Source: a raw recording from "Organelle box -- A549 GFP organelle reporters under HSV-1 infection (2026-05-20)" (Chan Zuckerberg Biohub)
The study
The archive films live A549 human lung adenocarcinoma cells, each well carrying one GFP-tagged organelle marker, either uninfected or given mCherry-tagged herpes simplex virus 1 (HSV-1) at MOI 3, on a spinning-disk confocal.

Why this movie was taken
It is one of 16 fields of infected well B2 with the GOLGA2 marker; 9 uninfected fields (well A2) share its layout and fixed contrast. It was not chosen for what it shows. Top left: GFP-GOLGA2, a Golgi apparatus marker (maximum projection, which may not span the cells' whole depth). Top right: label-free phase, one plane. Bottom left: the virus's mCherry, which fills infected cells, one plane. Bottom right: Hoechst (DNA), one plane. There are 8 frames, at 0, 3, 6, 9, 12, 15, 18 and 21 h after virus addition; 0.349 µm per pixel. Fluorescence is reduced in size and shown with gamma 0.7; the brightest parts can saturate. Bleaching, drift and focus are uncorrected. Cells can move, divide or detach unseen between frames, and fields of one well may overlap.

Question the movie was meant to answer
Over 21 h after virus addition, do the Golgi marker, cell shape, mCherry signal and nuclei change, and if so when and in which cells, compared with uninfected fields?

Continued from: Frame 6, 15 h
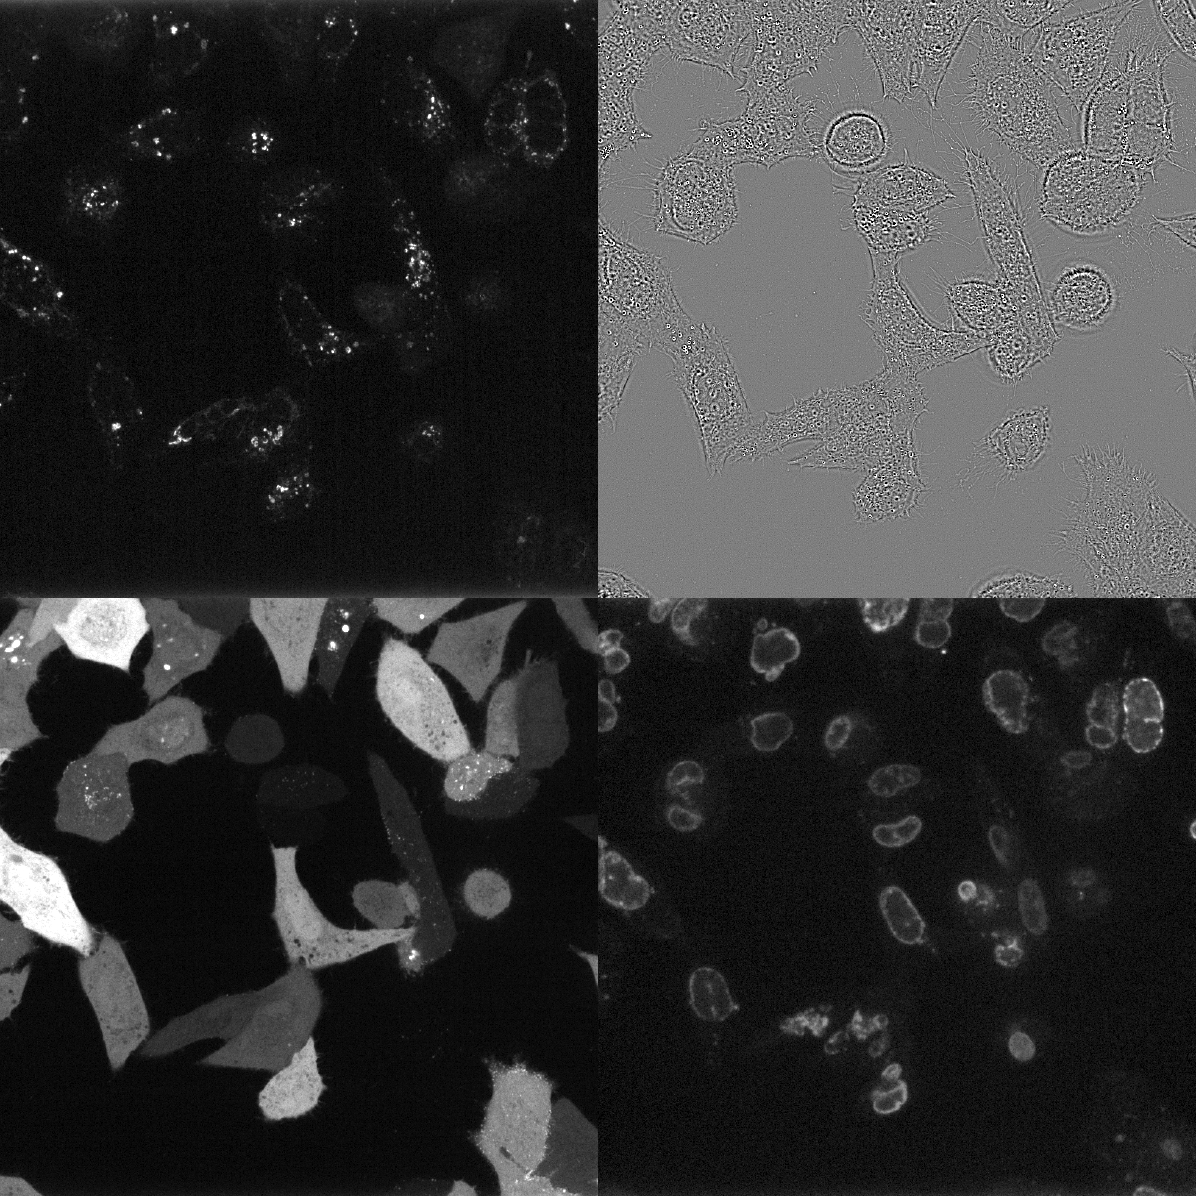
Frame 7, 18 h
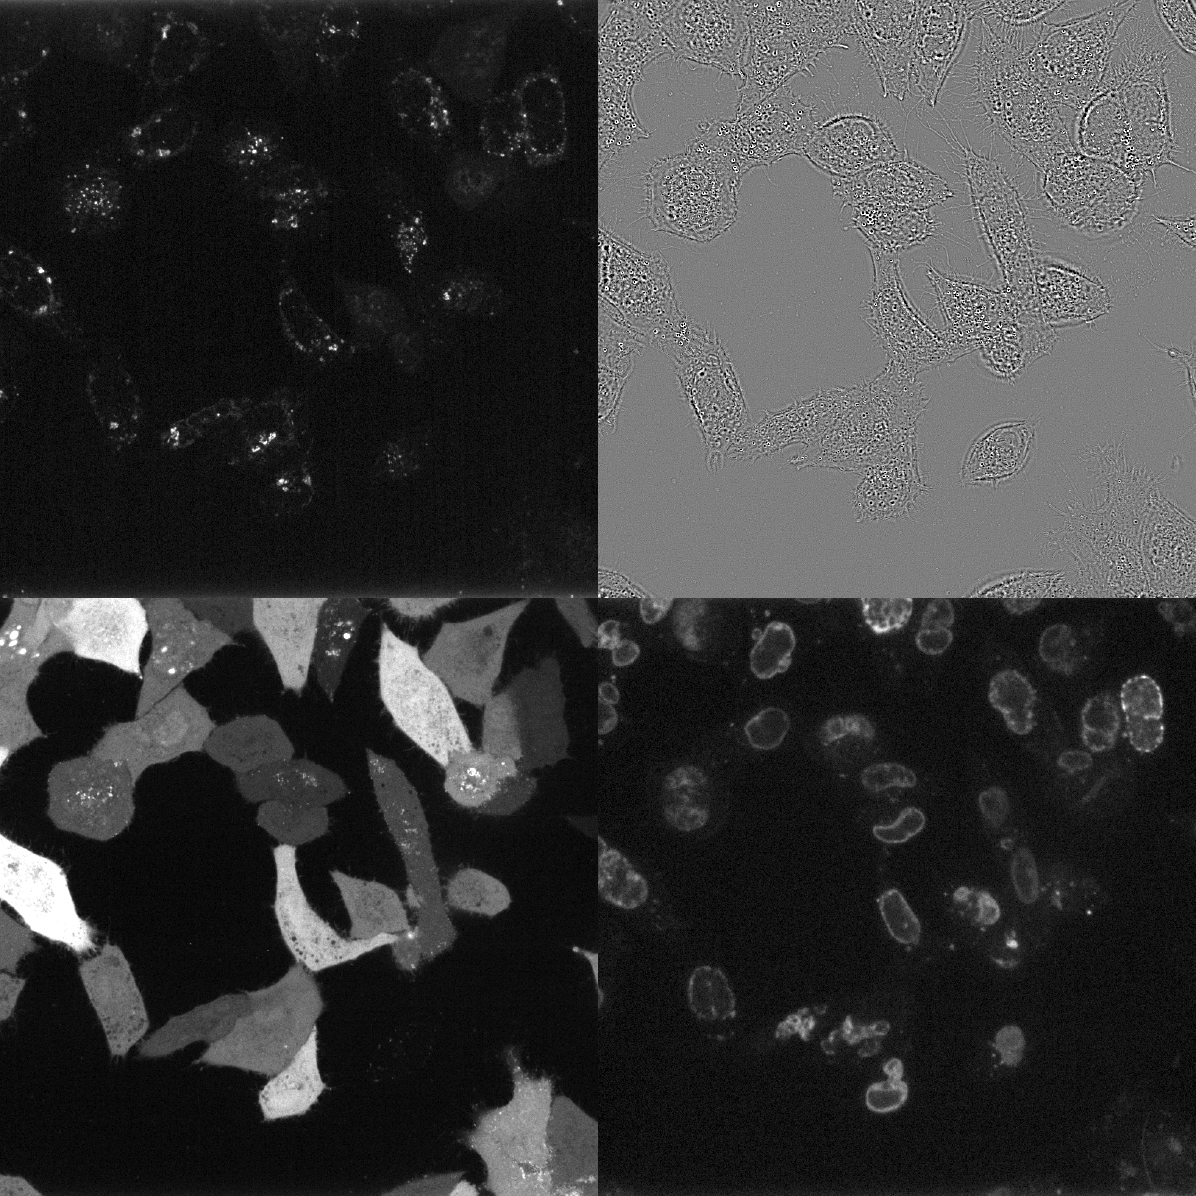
Viral expression is catching up in the late responders: mCherry has risen clearly in the central pair, the long cell and the upper-central cell. Many earlier positives have levelled off, including dim ones well below saturation, so the plateau is real and differs from cell to cell; the left-edge cell is too near the display limit to judge. The pair's chromatin rims were already present at 15 h, so strong reporter signal again follows nuclear remodelling. Small mCherry foci have multiplied near the nucleus of one pair member and along the long cell.

Rounding is proving reversible. The upper-central cell has partly flattened, and the round cells on either side of the long cell have respread, all while still positive, so their rounding was not terminal. As the upper-central cell flattened, its few adjacent GOLGA2 puncta loosened a little further; real dispersal and simple flattening could both contribute.

Mottling of the upper-left cell's nucleus, persisting after that cell has spread, fits replication compartments. Dark, mCherry-excluding vacuoles remain conspicuous in the branching and lower-left cells, possibly swollen endosomes or other membrane compartments. The lower pair shows a distinct boundary, as expected for two cells. The contracted lower-right cell has a scatter of mCherry specks and only a trace of diffuse signal.

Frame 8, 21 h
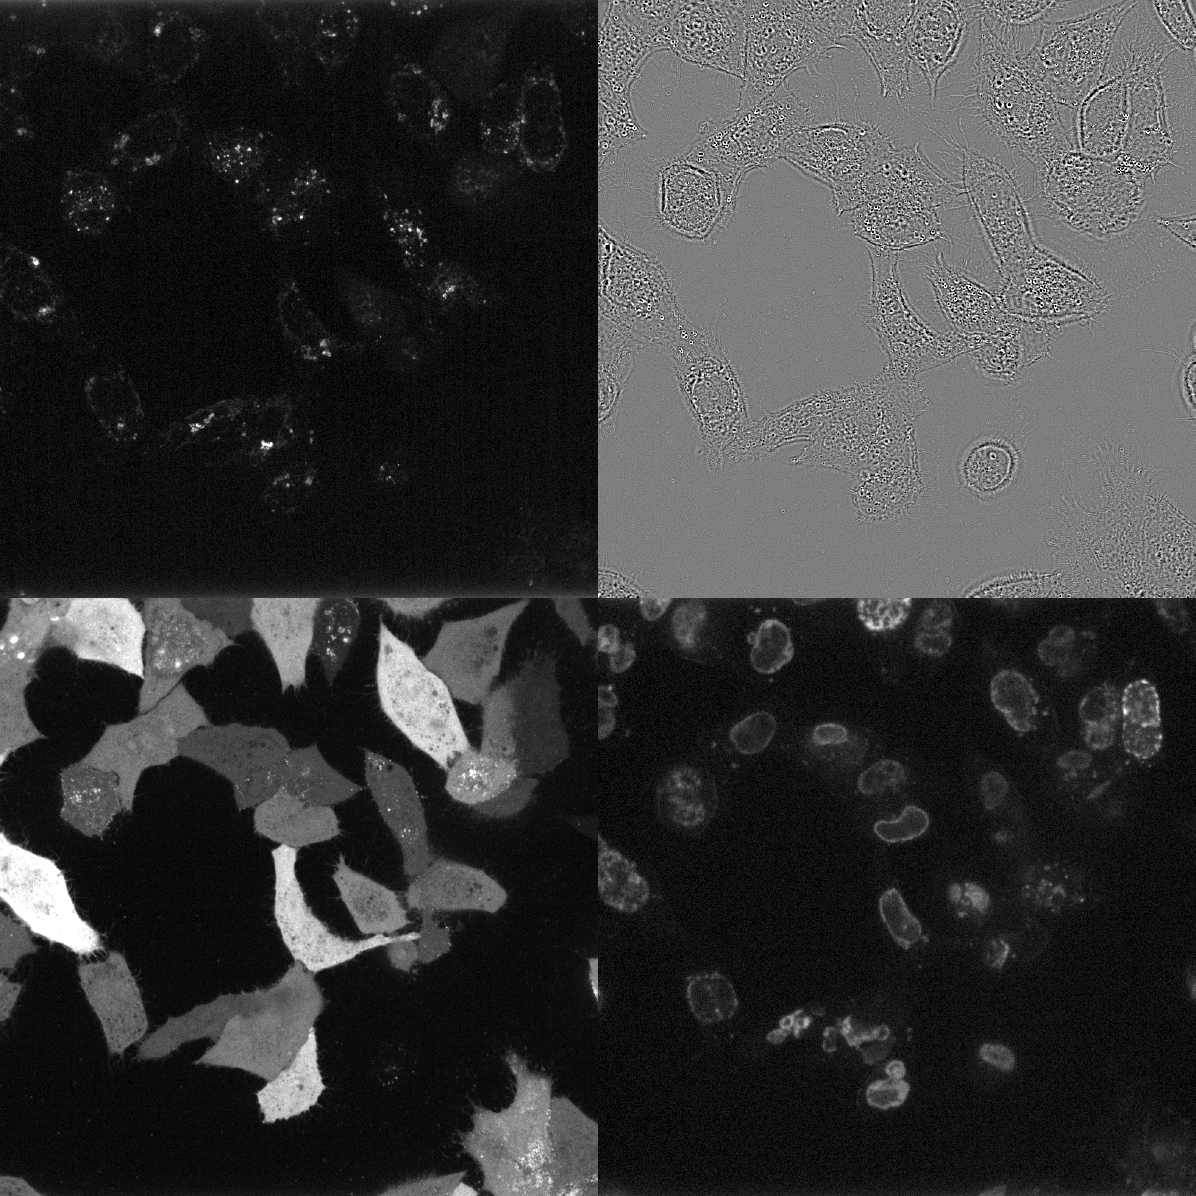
By 21 h nearly every cell in the field is expressing viral genes, and most infected cells remain attached with intact outlines, so infection has reorganised them without widespread lysis. Reporter still rises in the lower member of the central pair. The upper-central cell has spread further and now overlaps that pair, with its GOLGA2 puncta more widely scattered beside a rim-bright nucleus, so dispersal progresses as this cell flattens. The round cell beside the long one has also extended over it.

Shape changes run both ways: the upper-left cell has contracted sharply, its GOLGA2 puncta and mCherry foci now packed closer together. The lower-right cell has rounded up further with only faint mCherry specks, so stress or a stalled infection is possible. Vacuoles in the branching cell are smaller, suggesting reversible swelling, though focus may contribute.

Across this field, chromatin margination often preceded strong reporter and Golgi dispersal generally accompanied infection. Uninfected fields at the same hour are close to confluent, keep clustered or crescent-shaped juxtanuclear GOLGA2 and show essentially no chromatin rims. Dispersed Golgi, margination and persistent gaps in the sheet therefore belong to the infected well, not to time in culture or imaging.

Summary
HSV-1 delivers its genome to the nucleus, replicates it there, and uses cellular membranes for assembly. In this field, infection progressively rebuilt the A549 nucleus and Golgi without widespread lysis. At 0 h, most cells gathered GOLGA2 into one juxtanuclear cluster and had textured chromatin. By 3 h, some cells had rounded without clear mCherry. At 6 h, a minority expressed mCherry (about 8 of 30 measured nuclei), with GOLGA2 scattered and chromatin rim-concentrated in some. Expression reached about 17 of 26 by 9 h, most cells by 12 h and most late central cells by 15 h, rising in late responders through 21 h while many early positives levelled off. This staggering probably reflects dose, entry time or secondary spread; onset is known to vary by more than 3 h between cells in ordinary HSV-1 infections (PMC5671993).

Golgi clusters opened into puncta, strings and perinuclear rings, probably through lost microtubule anchoring or altered membrane traffic. Nuclei acquired sharp rims with cleared interiors, consistent with replication compartments displacing chromatin. Many cells contracted, but several later respread while still positive.

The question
Largely answered. All four features changed. mCherry was not clearly present at 0 or 3 h, was patchy at 6 h and nearly field-wide by 21 h. GOLGA2 opened in a few cells at 3 h, mainly in positive cells at 6 h and widely by 15–21 h; compact clusters persisted in some negative neighbours to 12 h. Chromatin rims were visible in one nucleus at 3 h, in several at 6 h and common by 12 h. Shape changed from 3 h, in both directions, and also in reporter-negative cells, so it is the least specific.

Three uninfected fields give the contrast. Over 21 h their segmented nuclei rose from about 30 to 49–59 while this field stayed near 35; their cover grew to 93–100% while this field's fell from 70% to 60%. They kept clustered GOLGA2: the size-weighted GOLGA2 patch shrank 1.5–2.7-fold, partly through dimming, against about ninefold here. Rims marked no more than 2 nuclei at any time. A second infected field showed the same Golgi and nuclear changes. Division and bleaching occur without virus, but do not produce this pattern. All fields come from one infected and one uninfected well. Three-hour gaps and single-plane nuclei limit the ordering of events.

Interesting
1. Chromatin margination appears with the first traces of reporter, well before strong signal. The central branching cell had a rim at 9 h with mCherry just above background, and the central pair gained rims and faint mCherry together by 15 h. Only the bilobed nucleus, rimmed at 3 h in a cell clearly positive at 6 h, suggests margination before the reporter. Fairly sure of the first, unsure of the second; image every 10–15 minutes with an ICP4 or ICP8 marker, with and without a viral DNA polymerase inhibitor.

2. Infected cells can respread after rounding. The upper-central cell was round but reporter-negative at 12 h, round and positive at 15 h, then flattened by 18–21 h as its GOLGA2 scattered. Adhesion loss may be transient and separable from Golgi dispersal. Fairly sure of respreading, unsure of its cause; track adhesions and microtubules in infected and uninfected cells.

3. The lower pair contains fragmented or multilobed DNA, yet stays spread and increasingly positive from 12 to 21 h. This could be abnormal division in infected cells rather than apoptosis. Low confidence, because cell identity before 9 h is uncertain; follow mitosis with frequent imaging, a lamin marker and a caspase reporter.

